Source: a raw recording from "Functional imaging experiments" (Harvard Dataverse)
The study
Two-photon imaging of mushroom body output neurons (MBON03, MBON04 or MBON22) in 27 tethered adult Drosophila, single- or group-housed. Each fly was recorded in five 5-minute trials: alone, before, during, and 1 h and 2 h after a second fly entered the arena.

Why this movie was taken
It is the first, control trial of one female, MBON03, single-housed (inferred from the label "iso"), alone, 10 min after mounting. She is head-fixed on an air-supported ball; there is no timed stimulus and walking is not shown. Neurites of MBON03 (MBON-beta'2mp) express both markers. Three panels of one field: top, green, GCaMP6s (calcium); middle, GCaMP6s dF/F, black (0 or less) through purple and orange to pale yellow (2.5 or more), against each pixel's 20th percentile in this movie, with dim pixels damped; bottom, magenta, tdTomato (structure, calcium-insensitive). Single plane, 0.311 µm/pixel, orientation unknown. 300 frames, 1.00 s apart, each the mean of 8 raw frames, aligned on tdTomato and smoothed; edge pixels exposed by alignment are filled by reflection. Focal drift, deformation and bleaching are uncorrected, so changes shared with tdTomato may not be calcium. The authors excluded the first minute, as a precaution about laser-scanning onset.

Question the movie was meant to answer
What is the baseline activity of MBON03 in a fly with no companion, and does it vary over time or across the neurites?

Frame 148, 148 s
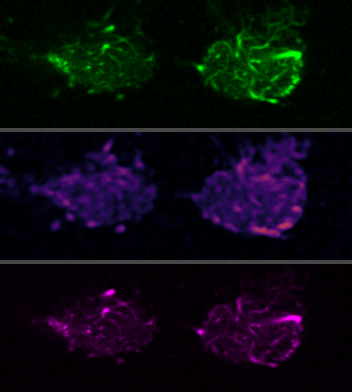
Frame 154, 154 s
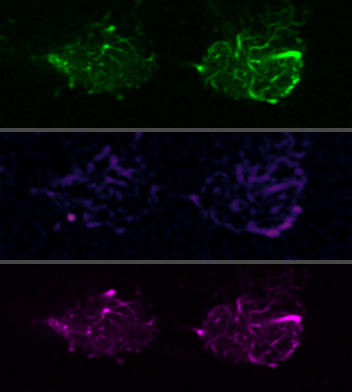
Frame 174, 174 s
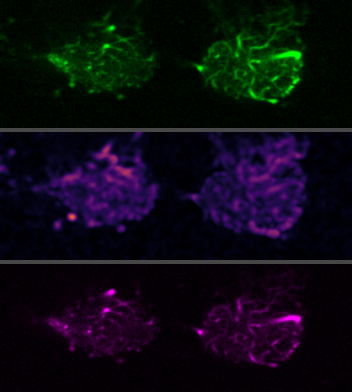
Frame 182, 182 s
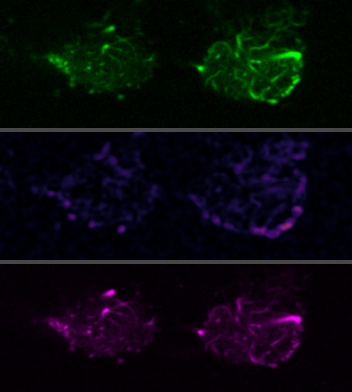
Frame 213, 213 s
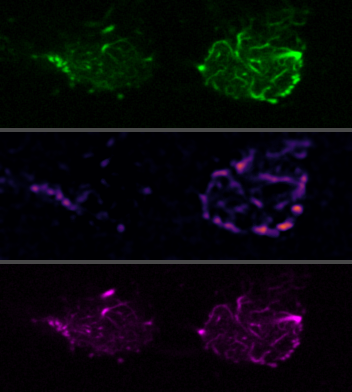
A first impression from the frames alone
Brain jumps toward the forked-branch view often coincide with rises in MBON03 calcium. In the frames, the tissue shifts at about 129, 145, 155, 170, 223 and 256-258 s, and GCaMP6s dF/F then fills the fine mesh. The rise is still there once the usual tdTomato branches return: 217 and 228 s share a view, as do 255 and 257 s. Displacement alone therefore does not explain it. Inference: the jump may report a self-generated movement (proboscis, leg or abdomen) accompanied by a state signal that reaches both MBON03s. From other work, movement-related activity is widespread in the fly brain. The direction of cause is unknown, and the coincidence was noticed during viewing rather than tested in advance.

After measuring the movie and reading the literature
Calcium rises often start with brain shifts
In one tethered fly, 45 of 55 calcium rises in a pair of memory-centre output neurons came with a shift of the brain under the microscope (about 33 expected by chance), but most shifts brought no rise, image-shift effects are only partly excluded, and no behaviour was visible.

What cannot be shown comes first. No frame-matched behaviour, calcium-insensitive green control or second fly was available, so the movement reading is untested. The strictest test I could run came out weak.

MBON03 carries information out of the beta'2 compartment. Its baseline in this fly is not flat: the fine mesh of both arbors brightens and fades over seconds, left and right together (ratio correlation 0.65-0.91). The first reader saw that rises often come with a shift of the brain towards a forked-branch view.

The coincidence is there. View was scored from tdTomato and calcium from GCaMP/tdTomato in the mesh. In the main movie 10 of 10 rises had a jump nearby, against 62% by chance. Over five trials it was 45 of 55 against 32.6 expected; in the four trials where the pattern had not been noticed first, 35 of 45 against 26.3, p=0.0025. Onsets cluster 0 to 1 s after jumps, 29 against 12.5 expected. It is one-sided: only 45 of 112 jumps carry a rise, the largest jump in the main movie carries none, and jump size is uninformative.

Could single-plane imaging, 1-s averaging and rigid alignment produce it? In part. Jump frames blur or change the neurites in view, and pseudo-rises detected in tdTomato coincide with jumps as well, 40 of 56 against 33.3, though not in the main movie (5 of 10). Against a purely optical account, tdTomato changes are about 6-10 times smaller than GCaMP's, and the reader's pairs hold: frames 217 and 228 match at r=0.988 with GCaMP up 0.32 and 0.13 log units and tdTomato flat. Best-matched frames after jumps are brighter on average (p=0.00015), also after conditioning on the low calcium at which jumps tend to occur. Yet requiring r>0.97 and at least 4 s leaves rises in 30 of 57 jumps, p=0.03 left and 0.07 right, not significant in the other four trials, reversed in the 1 h trial and unmatched in the 2 h trial.

So the calcium events are real, and a loose true association with brain shifts is more likely than not. A movement of the fly plus a state signal fits, since beta'2 dopamine axons are reported active in walking and walking raises brain activity broadly. A jolt with a sensory response fits too. The nearest opened paper, PMC7873103, covers the input neurons; what remains is a hint, in one fly, that MBON03 shares the signal. The source paper was not found.

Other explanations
1) Focal-shift artefact in timing: a view change dims or brightens the mesh, so a rise is timed or detected at the jump. For: tdTomato pseudo-rises also coincide (40 of 56), and strict matched rises are weak; jump-frame dF/F hot spots are neurites entering the plane. Against: tdTomato amplitude is about 6-10 times smaller, the main movie's tdTomato shows no excess (5 of 10), and matched pairs stay brighter. As full explanation 15%; partial contribution very likely.
2) Chance or regression to the mean: jumps occur at low calcium (r -0.44 to -0.75), both rhythmic. Against: circular shifts and conditioned test. 10%.
3) External jolt or air disturbance moving the brain and evoking a sensory response: not excluded, no log. 15%.
4) MBON03 activity or an upstream command drives the movement: rises do not precede jumps, but 1-s frames and indicator lag leave it open. 10%.

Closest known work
Nearest: PMC7873103 (opened at passages; review): beta'2 and other dopaminergic compartments are active during walking (citing Siju et al. 2020, not opened). Same compartment and kind of signal; differs in cell type (dopamine input, not MBON03) and in measured walking. Left as new: only the suggestion that MBON03 output shares it.
PMC10168698 (opened at passages): brain-wide activity tied to walking bouts; no MBON03 in passages read.
PMC6395010 (opened at passages): global rise with walking, little with grooming, strong in dopamine neurons; light-field, proboscis immobilised.
PMC10076225 (opened at passages): ascending neurons carry walking and proboscis-extension state; notes behaviour-induced tissue motion.
PMC7606933 (opened at passages): bumblebee mushroom body extrinsic neurons vary with walking speed; other species and method.
PMC4416108 (opened at passages): MBON-beta'2mp among M4/6, odour responses; no movement analysis in passages read.
PMC6197219 (opened at passages): GCaMP6s/tdTomato in nerve cord of behaving flies.

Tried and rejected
Jump size as predictor of rise: none. Event averages at +1 to +4 s: mixed, view contaminated. Leaky integrator of view score: inconsistent. Reverse jumps as negative control: not clean, since directions alternate within seconds; excess in 4 of 6 threshold pairs. tdTomato pseudo-rises as negative control: not clean, 40 of 56. Strict view match: 30 of 57, weak. Duplicate frames: none; saturation about 0.1%.

